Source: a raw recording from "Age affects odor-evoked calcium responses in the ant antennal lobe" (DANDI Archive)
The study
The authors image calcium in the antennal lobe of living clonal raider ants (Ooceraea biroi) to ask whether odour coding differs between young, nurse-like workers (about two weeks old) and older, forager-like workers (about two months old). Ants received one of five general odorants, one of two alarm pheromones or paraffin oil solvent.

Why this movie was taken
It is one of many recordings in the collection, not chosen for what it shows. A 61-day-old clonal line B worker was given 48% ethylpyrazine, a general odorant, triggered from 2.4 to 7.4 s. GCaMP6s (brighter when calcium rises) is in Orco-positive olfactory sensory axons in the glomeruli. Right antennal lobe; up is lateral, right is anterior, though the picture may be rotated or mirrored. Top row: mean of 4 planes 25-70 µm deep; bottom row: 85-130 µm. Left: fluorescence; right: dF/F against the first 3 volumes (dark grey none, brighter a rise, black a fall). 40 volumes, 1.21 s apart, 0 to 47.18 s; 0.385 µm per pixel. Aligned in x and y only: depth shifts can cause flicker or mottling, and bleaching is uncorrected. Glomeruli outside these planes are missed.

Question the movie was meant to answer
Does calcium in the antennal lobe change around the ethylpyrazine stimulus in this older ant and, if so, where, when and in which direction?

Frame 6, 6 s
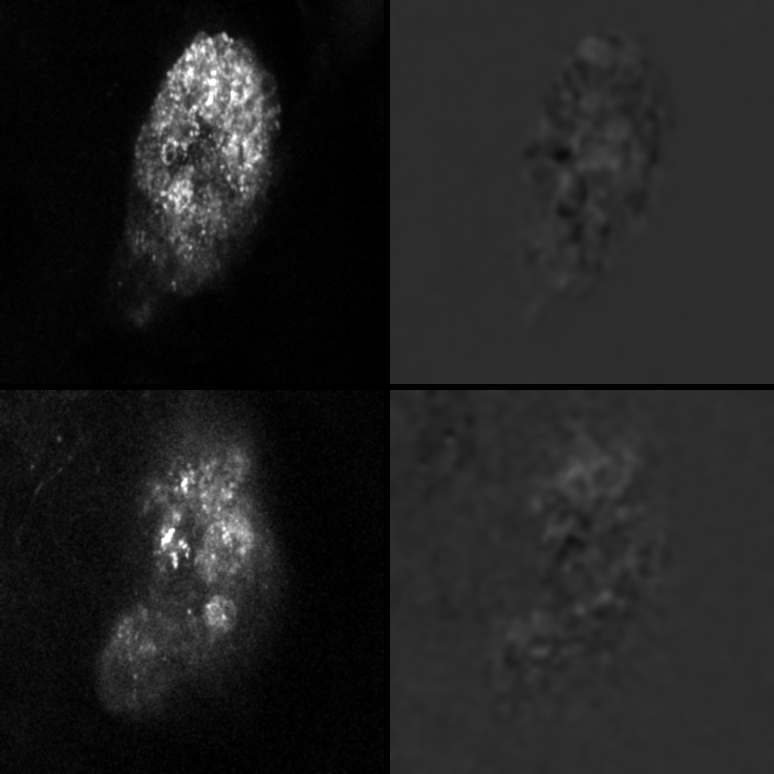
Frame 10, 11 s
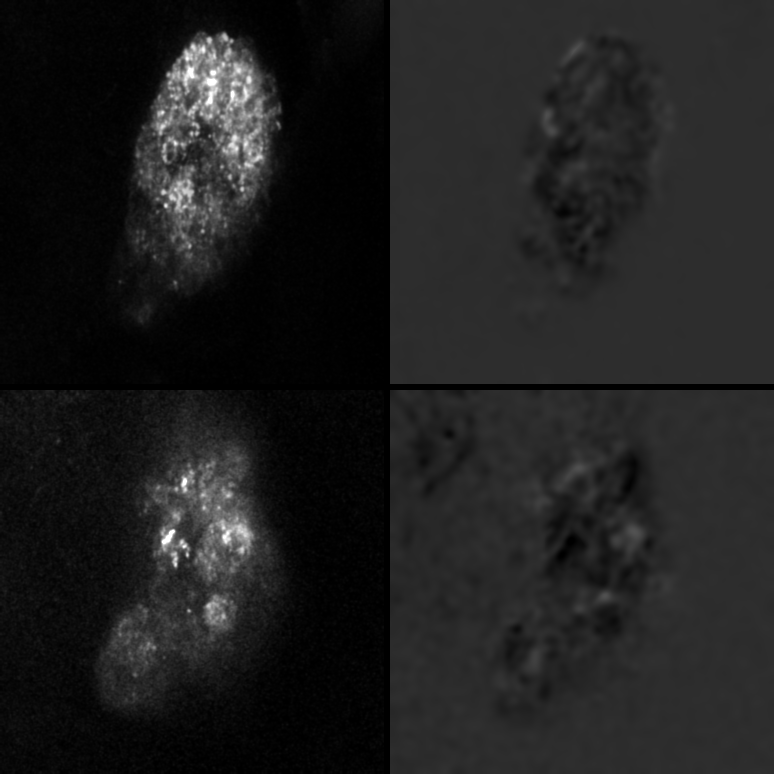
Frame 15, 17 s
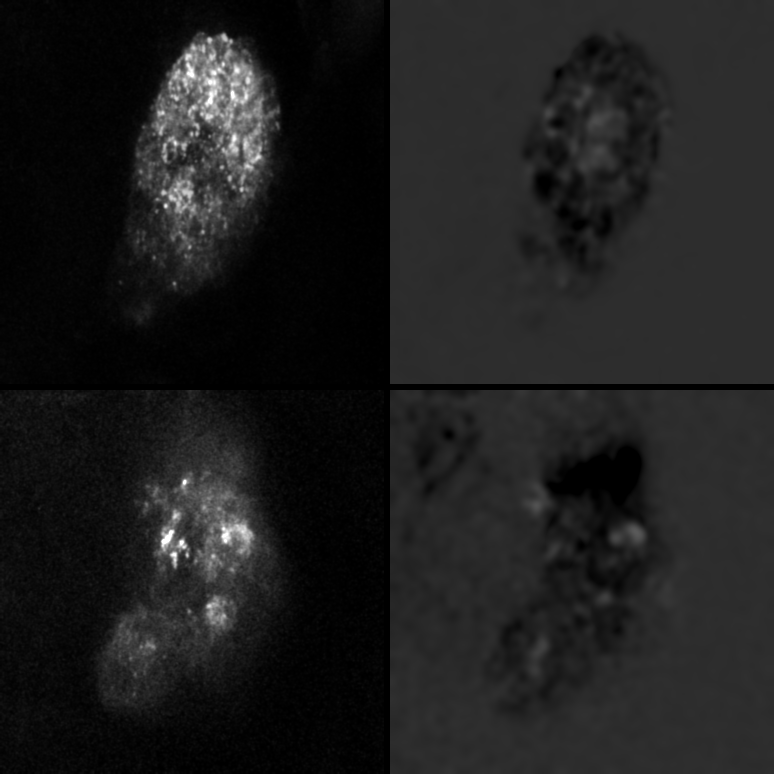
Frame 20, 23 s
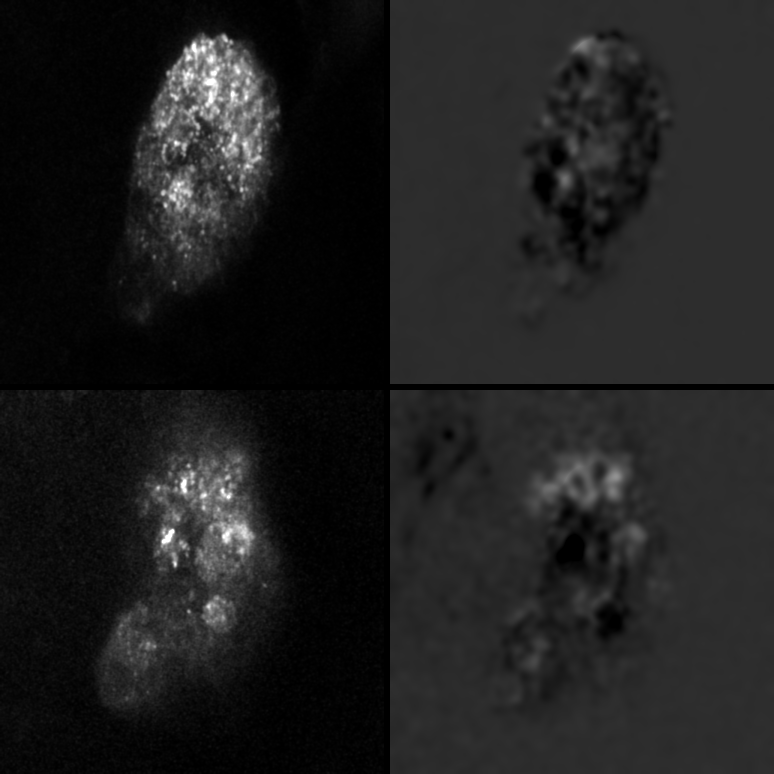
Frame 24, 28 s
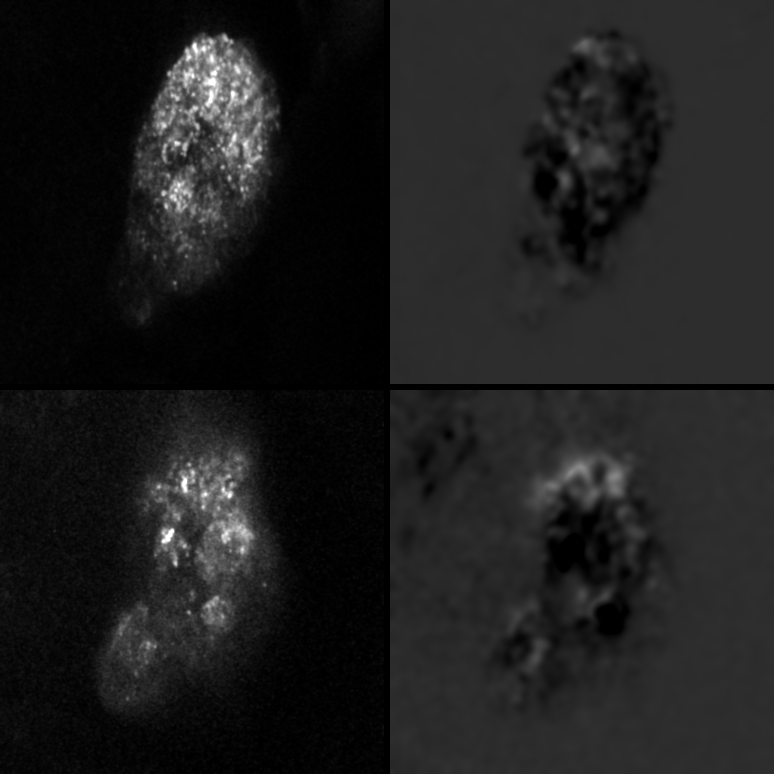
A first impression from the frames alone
One compact, probably odour-driven calcium rise begins near odour offset and lasts about 20 s. Seen: this group brightens gradually from 7-8 s, is a distinct rounded spot by 11-12 s, and stays up through 13, 17 and 18 s, when the lateral terminals collapse. It is still visible at 23-27 s. Known: the odour was triggered at 2.4-7.4 s, and GCaMP6s decay alone should not last 20 s. From the notes: this ant's other ethylpyrazine trial brightens the matching site and its ethanol trial does not. Inference: one glomerulus, or two neighbours, receives sparse and prolonged receptor-neuron input. Lingering odour, tonic firing or slow calcium clearance could each prolong it.

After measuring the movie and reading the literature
Ethylpyrazine lights one ant glomerulus long after
In all four ethylpyrazine recordings examined, from three old ants, one small cluster of smell-neuron endings lit up and stayed bright for 20 seconds or more after a five-second puff, though why it stays bright is untested.

Not run: solvent trials, trial order, 3D registration, odour time course, antennal recordings. What follows shows a response, not its cause.

Most of the lobe shows no clear response in this movie, and brain motion dominates. One compact group of sensory endings on the anterior side is the exception. It brightens from 8.5 s to about +25% by 15-23 s. Relative to its surround it rises by 0.25, more than any of 150 placebo sites. It does so when the rest of the lobe looks as at baseline, in the shape seen in this ant's other ethylpyrazine trial. Against this, whole-lobe components alone account for 73% of the trace, so some of its size may be depth motion. The first reader's duration of about 20 s is fair: by 33-40 s two of three measures are back at baseline. "Near offset" is only slow build-up; stronger trials start at 6.0-7.3 s.

A dominant long-lasting spot appears in 4 of 4 ethylpyrazine movies from three old ants, and a new rise there in 0 of 2 other-odour movies. In the three strong trials 90%, 99% and 45% of the peak remains at the end; clipping flattens two of them. Shape matches well in one of the two other ants and not in the other. One 4-methyl-3-heptanol site halves in about 8 s, but others in that movie stay up for 20-30 s, so persistence is not shown to be special to ethylpyrazine.

The weak rise in main comes with a bright starting glomerulus: 0.59 of the other trial's plateau, against 0.09 before that trial. Before the ethanol trial it is 0.82 and fades, and that trial's start resembles the other ethylpyrazine trial's end. Carry-over is plausible, about even odds. Against it, main lies at a different position or depth, its baseline is higher than what the ethanol trial ended with, and it never reaches the earlier plateau.

Processing: each panel averages four planes 15 µm apart, aligned in x and y only. Averaging could merge two glomeruli and depth drift could alter baselines; I measured fluorescence panels, so the dF/F display did not create the spot. The single excerpt per trial hides the intervals between trials.

The paper counts ethylpyrazine glomeruli but follows six that do not respond to it. Nearest known: fly receptor neurons held active for minutes by some odorants, reportedly including pyrazines, and then unresponsive (PMC4735300). New here is a possible ant case; lingering odour is not excluded.

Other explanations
1. Depth motion makes the spot: about 5%. Against: placebo sites, matched-state frames, template and three repeats. For: R2 0.73 from whole-lobe components; part of the amplitude may be depth.
2. Main's raised baseline is another depth or gain, not carry-over: about 35%. For: poor lobe match to the other trial. Against: the ethanol trial is well matched yet bright. Its fading could itself be partly depth drift (self-similarity falls to 0.73-0.91 late).
3. Odour lingers on the antenna or in the line: about 35% as cause of persistence. Against: one 4-methyl-3-heptanol site in another ant peaks at 10.9 s and halves by 19 s. For: other sites in that movie rise slowly and stay up for some 20-30 s, so slow responses are not unique to ethylpyrazine; volatility and stickiness differ.
4. Slow calcium clearance or GCaMP6s kinetics: about 20%. Same evidence for and against.
5. Receptor that stays active after the odour: about 45%. Fly precedent only; untested here.
6. Bleaching would lower, not raise, the signal. Clipping touches 7-11% of site pixels in the two strongest trials, flattening their plateaus; none in main.

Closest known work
PMC4735300 (opened), nearest: in Drosophila a 0.5 s pulse of some odorants keeps Or42b neurons firing for minutes and blocks later responses; it likens this to pyrazine ligands of Or33a and Or59b, citing Montague et al. 2011. Same: brief odour, one channel, long activity, a pyrazine class. Differs: fly, spike recordings, known receptors. Left as new: a sustained ethylpyrazine calcium response at a similarly placed glomerulus in an ant.
PMC3116233 (Montague et al. 2011): not in the open collection; known only through that citation.
PMC2841603 (opened): Camponotus projection-neuron calcium, return over several seconds and some prolonged tonic responses. Other cell type, species and odours.
PMC5960692 (opened): Drosophila receptor-neuron axons show prolonged post-odour calcium; other species and odours.
PMC11265976 (opened): same data; does not describe persistence in the text read.

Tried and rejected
A true off response: rejected, strong trials start at 6.0-7.3 s. My earlier reading that the rise in main lasts to the end of the clip: withdrawn, since raw dF/F and template amplitude return to or below baseline by about 33-40 s and only ROI/ring stays up. Bleaching, saturation or depth motion alone as the source: rejected. Ethanol trial as a clean negative: rejected, already lit. Cross-ant shape match in one ant: failed, 0.34. Whole-lobe regression: inconclusive, leans towards motion explaining much of the trace. 4-methyl-3-heptanol as proof that the setup is always fast: rejected, some of its sites are slow too.

